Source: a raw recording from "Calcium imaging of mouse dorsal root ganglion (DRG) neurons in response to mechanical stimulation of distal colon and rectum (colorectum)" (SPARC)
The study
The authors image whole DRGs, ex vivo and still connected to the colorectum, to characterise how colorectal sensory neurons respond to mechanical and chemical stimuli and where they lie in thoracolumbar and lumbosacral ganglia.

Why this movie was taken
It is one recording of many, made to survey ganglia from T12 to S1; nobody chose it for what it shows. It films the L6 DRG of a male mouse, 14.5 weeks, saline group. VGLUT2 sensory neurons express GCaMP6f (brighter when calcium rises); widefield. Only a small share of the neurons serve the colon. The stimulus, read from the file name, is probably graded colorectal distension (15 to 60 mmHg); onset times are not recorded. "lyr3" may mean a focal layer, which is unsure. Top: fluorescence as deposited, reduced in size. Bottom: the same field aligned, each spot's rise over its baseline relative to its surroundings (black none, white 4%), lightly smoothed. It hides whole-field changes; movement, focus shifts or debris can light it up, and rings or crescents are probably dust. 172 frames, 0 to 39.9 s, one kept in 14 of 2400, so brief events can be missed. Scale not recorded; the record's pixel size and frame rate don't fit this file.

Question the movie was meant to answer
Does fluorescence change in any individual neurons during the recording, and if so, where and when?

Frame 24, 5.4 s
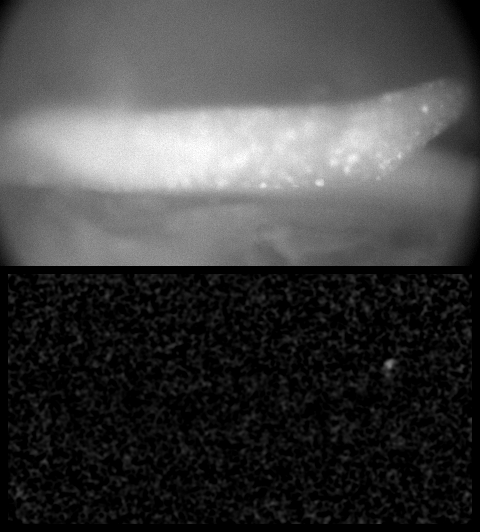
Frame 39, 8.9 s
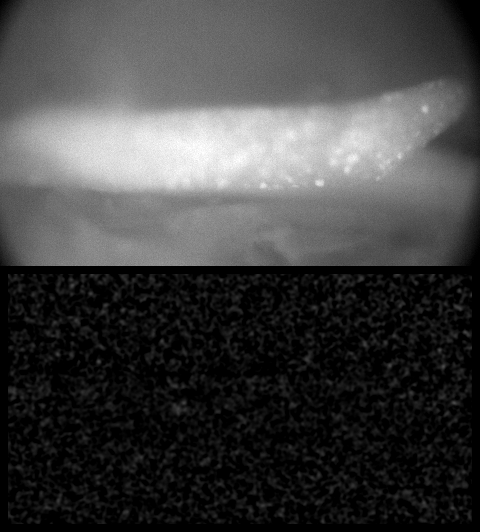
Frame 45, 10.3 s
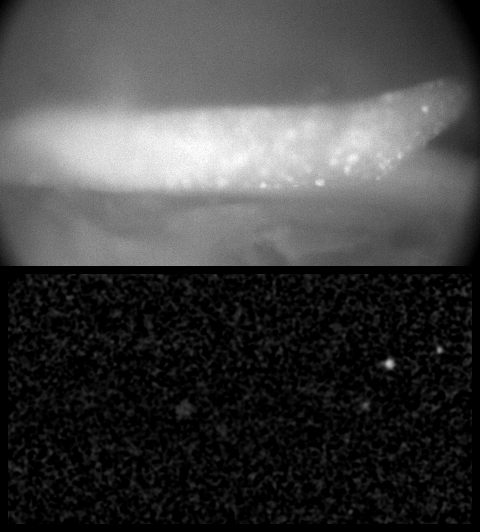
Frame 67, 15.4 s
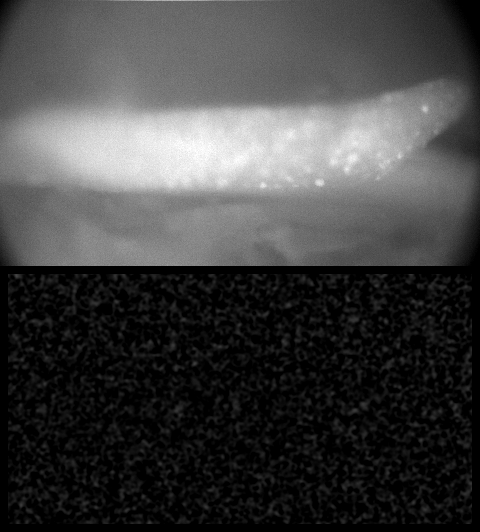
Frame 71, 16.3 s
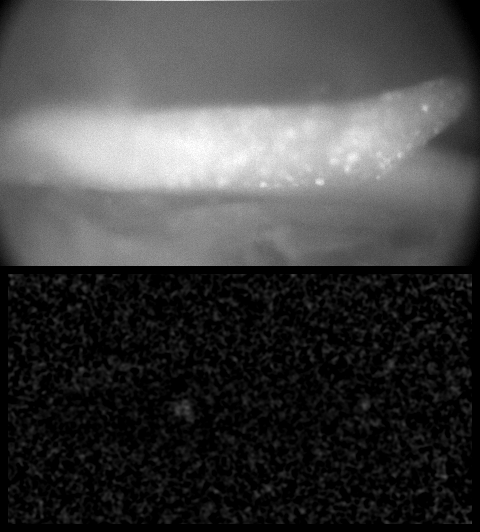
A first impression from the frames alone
The first neuron's response is non-monotonic: strong, strong, nearly lost, then back. Frames: it is clear in bouts one and two, weak and intermittent in the third (16.3, 19.4 and 21.0 s), and again sustained in the fourth (25.0 to 27.3 s), although displacement grows. Progressive adaptation or fatigue alone predicts no recovery in the fourth step. Inference: its ending may be unloaded in step three by local contraction or by redistribution of wall strain, or its threshold may have risen above load three but below load four. Spike failure before the soma could also hide firing.

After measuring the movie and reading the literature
A gut neuron that fades at one stretch
One site in a mouse sensory ganglion answers the second and fourth stretches of the gut but fades at the third, in 3 of 3 recordings of this one ganglion; the cause is untested.

What would settle the cause could not be run: there is no pressure trace, gut video, shuffled step order, muscle block or second mouse with a comparable cell. The pattern is seen; its mechanism is untested.

The neuron near the tapered end of this L6 ganglion does what the first reader described. In the registered raw fluorescence its soma rises 2.5, 3.7, 0.8 and 2.7 % over its surroundings in four steps. Bootstrap intervals separate the third value from the rest, and no mean of 113 control spots exceeded 0.69 % in any step. The tissue jumps four times for about 5 s each, matching the published 15, 30, 45 and 60 mmHg protocol. In step three the cell only flickers.

Image processing is unlikely to have made it. It is in the unsmoothed panel and in peak as well as mean values; contrast changes smoothly and motion errors are too small. A second neuron is at its maximum in that step, so some stimulus arrived. One measurement goes against a single cell in this movie: the signal's centre is 1.3 px off in step four, while the second neuron's centre stays put.

The useful new fact is repetition, 3 of 3 ramps on this ganglion: 3.1, 4.7, 2.4, 5.3 % in lyr2_1 and about 0, 1.5, 0.4, 1.8 % in lyr1_2. In lyr2_1 the soma is sharp and fixed to 0.2 px, so one cell is the simplest reading there. That dip is partial, and overlaps step one. The rest of the profile varies: step one is silent in lyr1_2, which also has a large after-release response.

Of 17 hand-picked site-records, 8 dip at step three and 9 do not. This count cuts both ways. It rules out complete stimulus failure, but leaves room for a somewhat weak third step that only some cells notice. I favour uneven loading of individual endings, at about 40 %, but N1 does not follow tissue displacement and has no consistent partner across ramps. The first reader dismisses adaptation too quickly: adaptation plus a stronger last step can give a dip and return. The weak prior response in lyr1_2 argues against that as the whole story.

The reader's nifedipine test is apt: the 2021 recipe lists none, the 2019 one does. The source paper sorts neurons by threshold and, in the parts read, does not discuss this pattern. The nearest paper opened, on cat bladder afferents, notes fibres that fall or plateau at high pressure and depend on prior activity. What is left as new is the return at the next step, at one site in one mouse.

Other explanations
1. Adaptation overcome by a stronger last step (about 25 %). The first reader says adaptation alone predicts no recovery; with a rising stimulus it can. For: step 2 is the largest of the first three steps in all three ramps and the gaps are only about 1-1.5 s. Against: in lyr1_2 step 1 is silent and step 2 weak (1.48 %), yet step 3 still falls to 0.40 %. Not excluded; needs shuffled order.
2. Imperfect delivery of the third pressure (about 20 %). For: 8 of 17 site-records dip at step 3, 4 of 7 in lyr2_1, and the same rig served every ramp. Against: 9 of 17 do not; N2 peaks there in two ramps; the tissue jumps at that step. A partial shortfall is not excluded without a pressure trace.
3. Two overlapping cells or a focus change (about 12 %). For: the N1 signal centre shifts 1.3 px in step 4 of main while N2's does not; a much larger after-release signal at this site in lyr1_2. Against: fixed centre and width in lyr2_1, smooth contrast.
4. Spike failure before the soma (about 3 %). T-junction filtering is reported in DRG (PMC9847955, abstract only); untested here.

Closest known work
Nearest: PMC4983075 (opened, passages), cat bladder afferents in sacral DRG. Its introduction says some fibres 'decrease their firing or plateau at high pressures', and responses depend on prior activity, with myogenic and neural causes proposed. Same: non-linear, history-dependent pressure coding. Differs: organ, species, method. Left as new: a fall at one step with return at the next, at one mouse colorectal site in three ramps.
- PMC7991386 (opened): same preparation and protocol; threshold classes only, which do not describe a drop-out with return.
- PMC6513768 (opened, passages): 791 neurons, same classes and 5-s steps, nifedipine in the bath; no third-step dip in the passages read.
- PMC3791392 (opened, passages): mouse rectal endings fire to maintained stretch in nifedipine, so contraction is not needed; no graded-step test seen in the passages read.
- PMC7712199 (opened, passages): says organ mechanics and ending models are not yet joined. Background only.
- PMC9847955, PMC4686302 (abstracts only): spike filtering in DRG.

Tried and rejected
- Focus loss at step 3: rejected; smooth contrast, fixed soma width in lyr2_1.
- Residual motion as the cause of the dip: rejected as too small. The local 1.3 px centre shift in step 4 of main stays unexplained.
- Display normalisation, smoothing, averaging: rejected; the dip is in the raw soma and in the 90th percentiles.
- Complete stimulus failure: rejected, N2 is maximal. Partial failure is not rejected.
- A dip general to all responders: not found, 8 of 17 site-records.
- Pressure ripple read from tissue displacement: no correlation with N1; weak test.
- Another mouse: two movies opened, no clear four-step responders; untested.
- Literature searches: no direct report; open-paper titles and abstracts only.

